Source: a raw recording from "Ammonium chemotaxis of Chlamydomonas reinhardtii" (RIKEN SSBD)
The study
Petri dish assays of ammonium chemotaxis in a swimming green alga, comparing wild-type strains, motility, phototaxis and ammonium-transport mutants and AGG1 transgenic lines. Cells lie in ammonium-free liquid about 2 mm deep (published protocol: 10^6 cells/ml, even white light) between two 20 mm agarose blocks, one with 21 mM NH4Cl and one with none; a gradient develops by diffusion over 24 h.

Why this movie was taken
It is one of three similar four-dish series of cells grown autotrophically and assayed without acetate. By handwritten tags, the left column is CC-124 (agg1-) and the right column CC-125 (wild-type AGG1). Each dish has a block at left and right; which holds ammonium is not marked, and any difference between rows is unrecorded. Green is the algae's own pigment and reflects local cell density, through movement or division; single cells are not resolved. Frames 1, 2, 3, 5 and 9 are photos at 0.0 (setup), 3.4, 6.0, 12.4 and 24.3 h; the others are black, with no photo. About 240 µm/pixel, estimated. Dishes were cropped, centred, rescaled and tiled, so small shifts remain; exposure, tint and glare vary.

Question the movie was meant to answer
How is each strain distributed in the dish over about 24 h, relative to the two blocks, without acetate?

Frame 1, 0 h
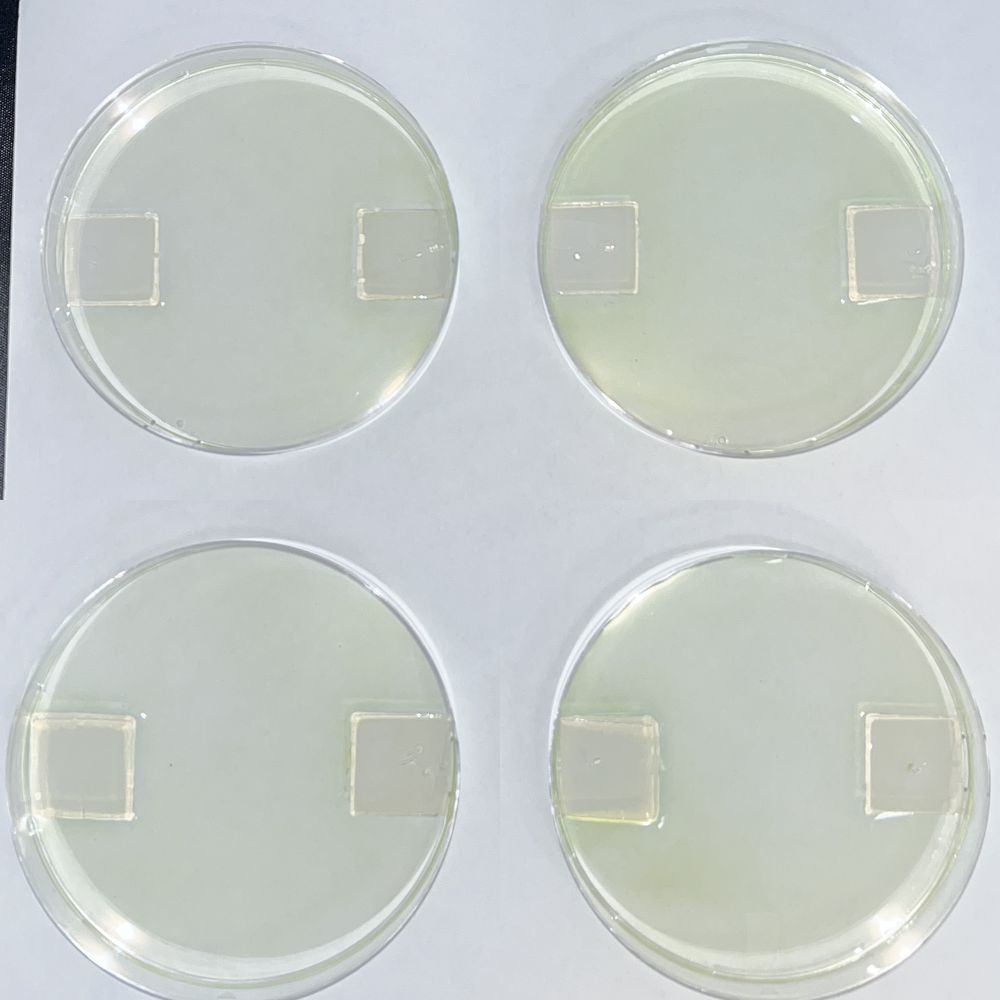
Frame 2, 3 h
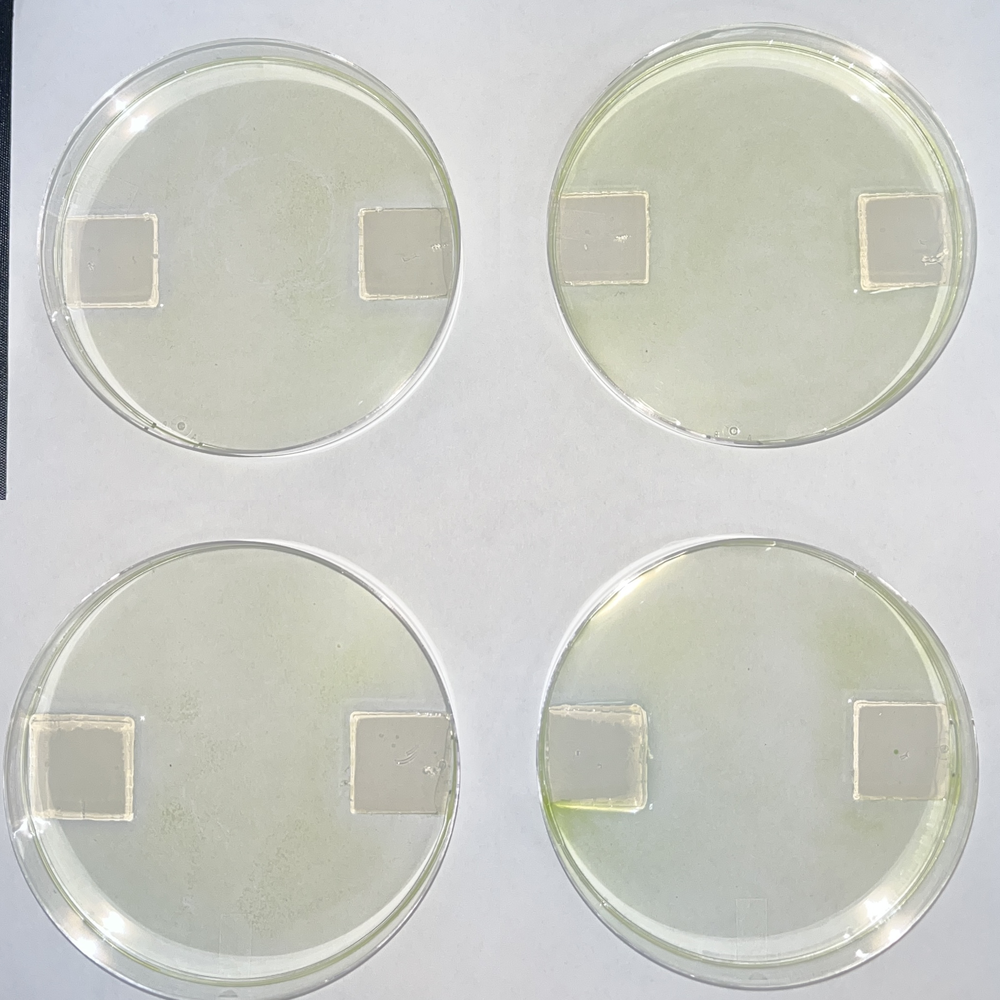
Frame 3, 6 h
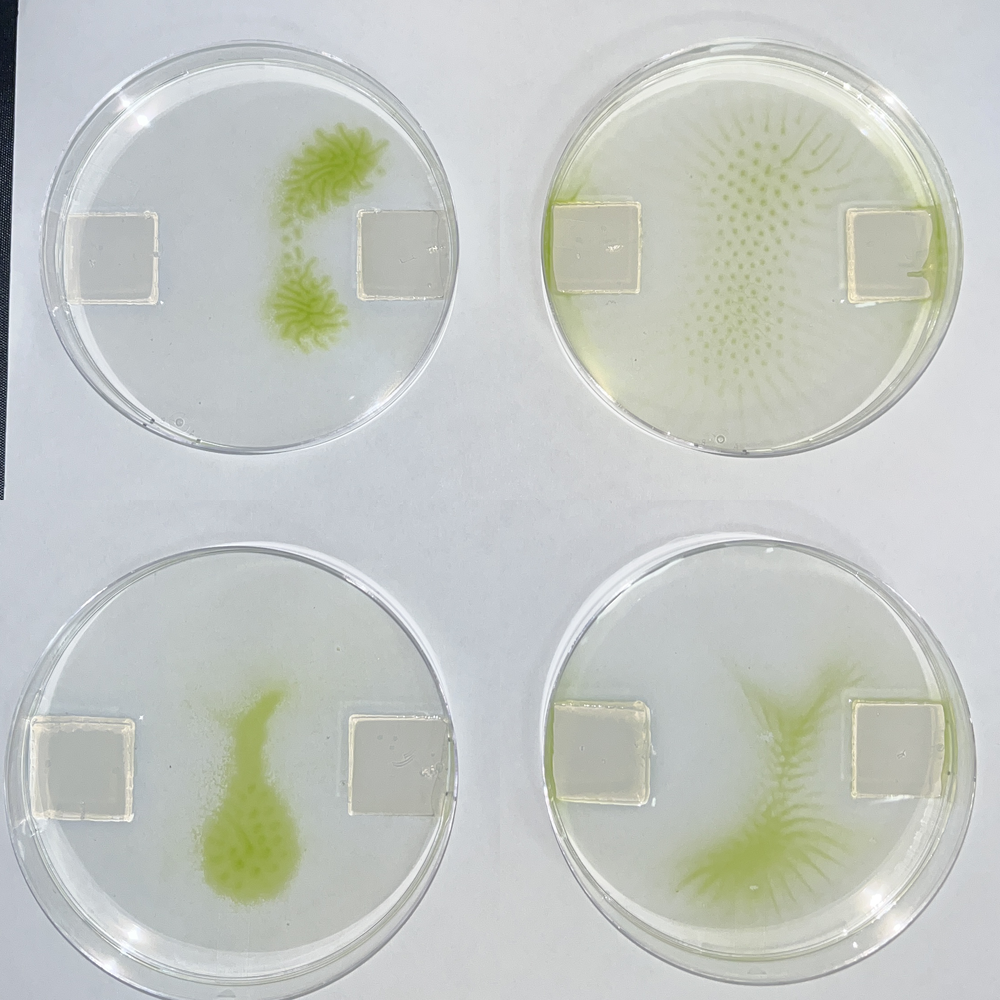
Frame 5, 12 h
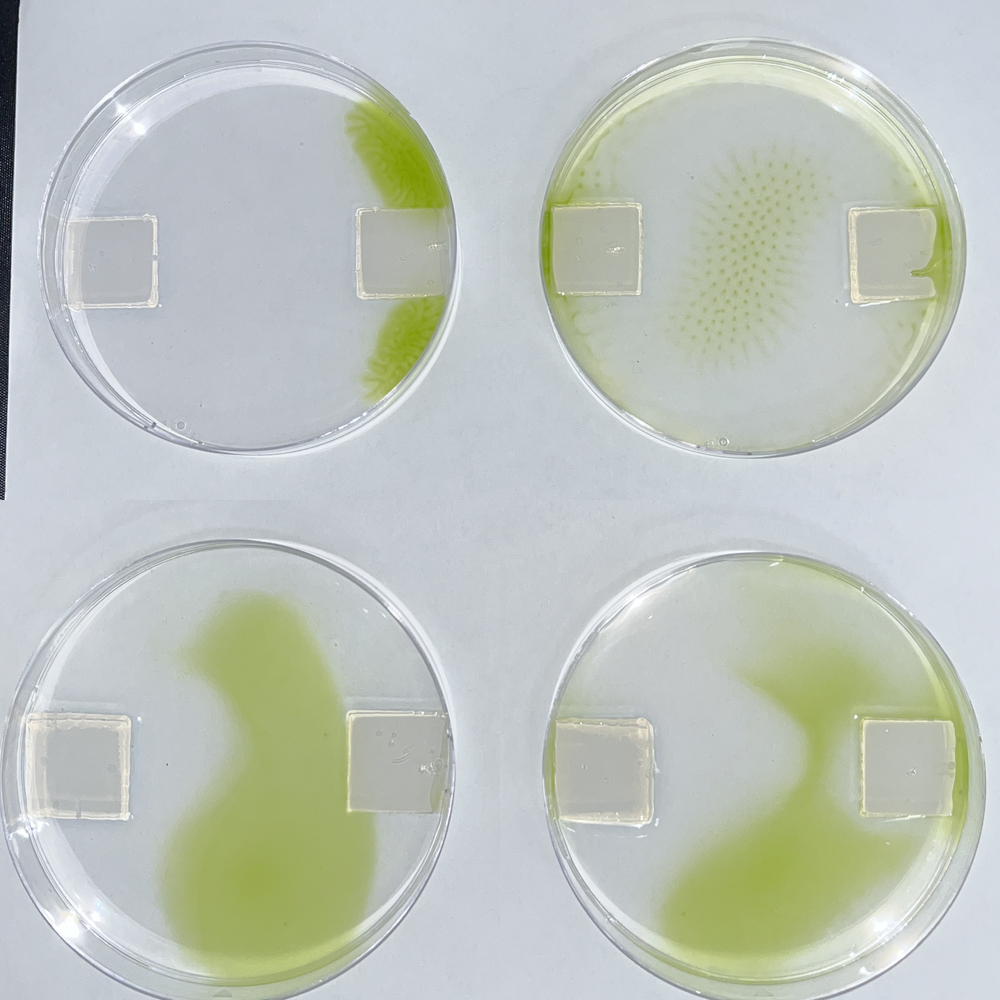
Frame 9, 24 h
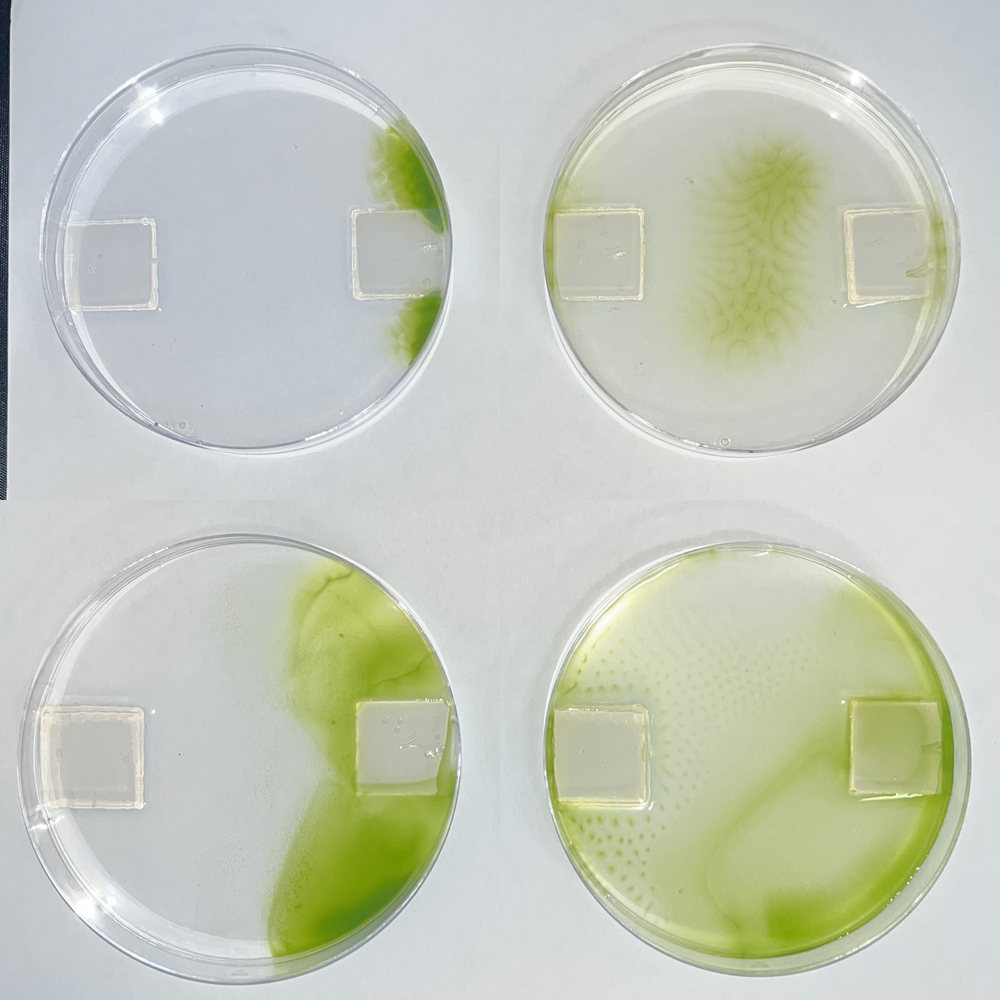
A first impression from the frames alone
Swarm state follows the row, not the strain: lower swarms green, enlarge and lose convection together. Seen: between 6 and 12.4 h both lower swarms become much larger, smooth green fields with no spots, while both upper swarms keep their convection texture and do not visibly gain pigment. The change is shared by two strains with different AGG1 status. Known: bioconvection needs enough upward-swimming cells, and Chlamydomonas resorb flagella before dividing. Inference: an unrecorded row factor (preculture age, nitrogen history, medium, inoculum or light) may have set growth and motility and outweighed genotype. A simple story of ammonium-fed growth fits poorly: upper CC-124, packed beside the right block, does not green, while the mid-dish lower swarms do.

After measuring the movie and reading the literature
Dishes green in pairs, sometimes across strains
In each of three algal dish experiments two of the four dishes turned clearly greener over about 12 hours, and in two of the three that pair contained both strains, which suggests an unrecorded shared condition; fading of the fine swimming pattern was striking only in the first experiment.

The limits come first. No tool here can show which dishes were lit, held ammonium or contained dividing cells, so the cause is untested. The row pattern fails in one of three series. The four packed CC-124 dishes that do not appear to green saturate the blue channel, so they say nothing about growth.

What is seen: swarms of both strains carry convection texture at 6 h. By 12.4 h in the main movie, both lower dishes have 3.7-4.2 times their starting signal, unlike upper CC-125 at 0.95. The area above a fixed signal about triples in both lower dishes and hardly appears in upper CC-125. Fine texture in the lower dishes falls by more than 70%, in unsaturated interior pixels, against 30% in upper CC-125. So the first reader saw a real difference, but texture also weakens in an upper dish, and the claim about upper CC-124 cannot be checked.

Replicates: two of four dishes green in 3 of 3 series, six of twelve dishes. The pair is the lower row in 7_27 but the right column, tagged CC-125, in 7_11. Thus 'row, not strain' holds in 2 of 3. Strong smoothing is confined to two of six greening dishes, both in the main movie; the other four fall less (28-56%).

Could imaging produce it? Partly. Photos are uncalibrated JPEG-like colour images, cropped, rescaled and sparsely timed. A non-greening 7_11 dish rose 2.2-fold by 3 h merely as cells packed, so signal ratios are not cell numbers. With local background subtracted the 6-to-12 h gains overlap between groups. Fixed-signal area and gamma-corrected ratios still favour real greening in the six dishes. Dilation by rescaling is far too small.

Explanation, inferred: an assay-level paired condition (0.65), most likely light versus dark (0.45). In 7_27 starting signal matches by column while fate follows row, against row-specific inoculum in that series. The paper used lit boxes and dark incubators elsewhere; cells without acetate cannot grow in the dark. Lit minimal-medium cells resorb and regrow flagella around division, which could explain smoothing and the spots back at 24.3 h, but settling or altered phototaxis would look alike. The slow rises in the upper CC-125 dishes (1.57 by 24.3 h in main; 1.76 by 11.6 h in 7_27) count against complete darkness.

The paper says chemotaxis is rare without acetate and cites Supplementary Fig. S6; its caption, not available, may name the rows. Probably this is an unlabelled arm and ordinary growth. The nearest opened result is PMC3273483; only the paired pattern itself is added.

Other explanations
1. Strain alone: contradicted by main and 7_27, where each strain is on both sides; fits 7_11. About 0.05 as sole cause.
2. Preculture age, nitrogen history or inoculum by row (first reader): disfavoured in 7_27 by column-matched 0 h signal; in main CC-124 dishes match (0.033, 0.032) but CC-125 do not (0.050, 0.035). About 0.2.
3. Non-greening dishes had no ammonium: fits, but the published protocol has one 21 mM block and no 0/0 dish is described in the parts read. About 0.15.
4. Strain plus chance or position effects on only three series: three movies are few. About 0.15.
5. Crowding hides gain in packed CC-124: true of the four packed CC-124 dishes, which are therefore uninformative; does not explain the two unpacked upper CC-125 dishes.
6. Redistribution, tint or tone curve alone: contributes. A non-greening dish (7_11 lower CC-124) rises 2.2x by 3 h as it packs (1.9x after undoing gamma), so about two-fold can arise without plausible growth. It does not explain area above a fixed signal tripling at similar core signal (main lower CC-124).
7. 7_11 tags or layout differ, making columns the condition: would unify the series; untestable.
8. Smoothing by settling, changed phototaxis or density rather than division: not separable without microscopy.

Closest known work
Nearest: PMC3273483 (opened, passages): minimal-medium cells grow only in light, resorb flagella just before division and regrow them. Same biology; differs in being synchronous liquid cultures with no swarms. Left as new: only the description that greening comes in pairs of dishes crossing strain in 2 of 3 series, with marked smoothing in one.
PMC10319813 (opened): same data; weak chemotaxis without acetate, light/dark arms elsewhere; no greening or texture analysis in the text read. PMC13014229 (opened, passages): light-driven accumulation of Chlamydomonas makes bioconvection rolls; no growth. PMC8707240 (opened, passages): Chlamydomonas recovering from nitrogen starvation under different light; no swarms. PMC11621555 (opened, passages): later chemotaxis paper of the same group; passages do not mention autotrophic assays. PMC10063821 and PMC12664618: abstracts only.

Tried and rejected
My first draft argued that a concave camera response makes the even 0 h state the maximum, so spreading could not raise the signal. Tested in a check, this failed: 7_11 lower CC-124, a non-greening dish, rose 2.2x by 3 h, and 7_27 lower CC-124 2.5x by 4 h. Replaced by area above fixed signal levels. Also withdrawn: that texture loss clearly accompanies greening in 7_27 and that upper dishes simply keep texture. Relative texture in a check does not give a clean test: gainers 0.023-0.054 at 12 h, others 0.078-0.312, but packed swarm edges inflate the latter and 7_11 gainers were already low at 5.6 h (0.063, 0.029). Fixed circles clipped edge swarms; refitted. No arm labels visible in 7_11 crops. Searches: checks.

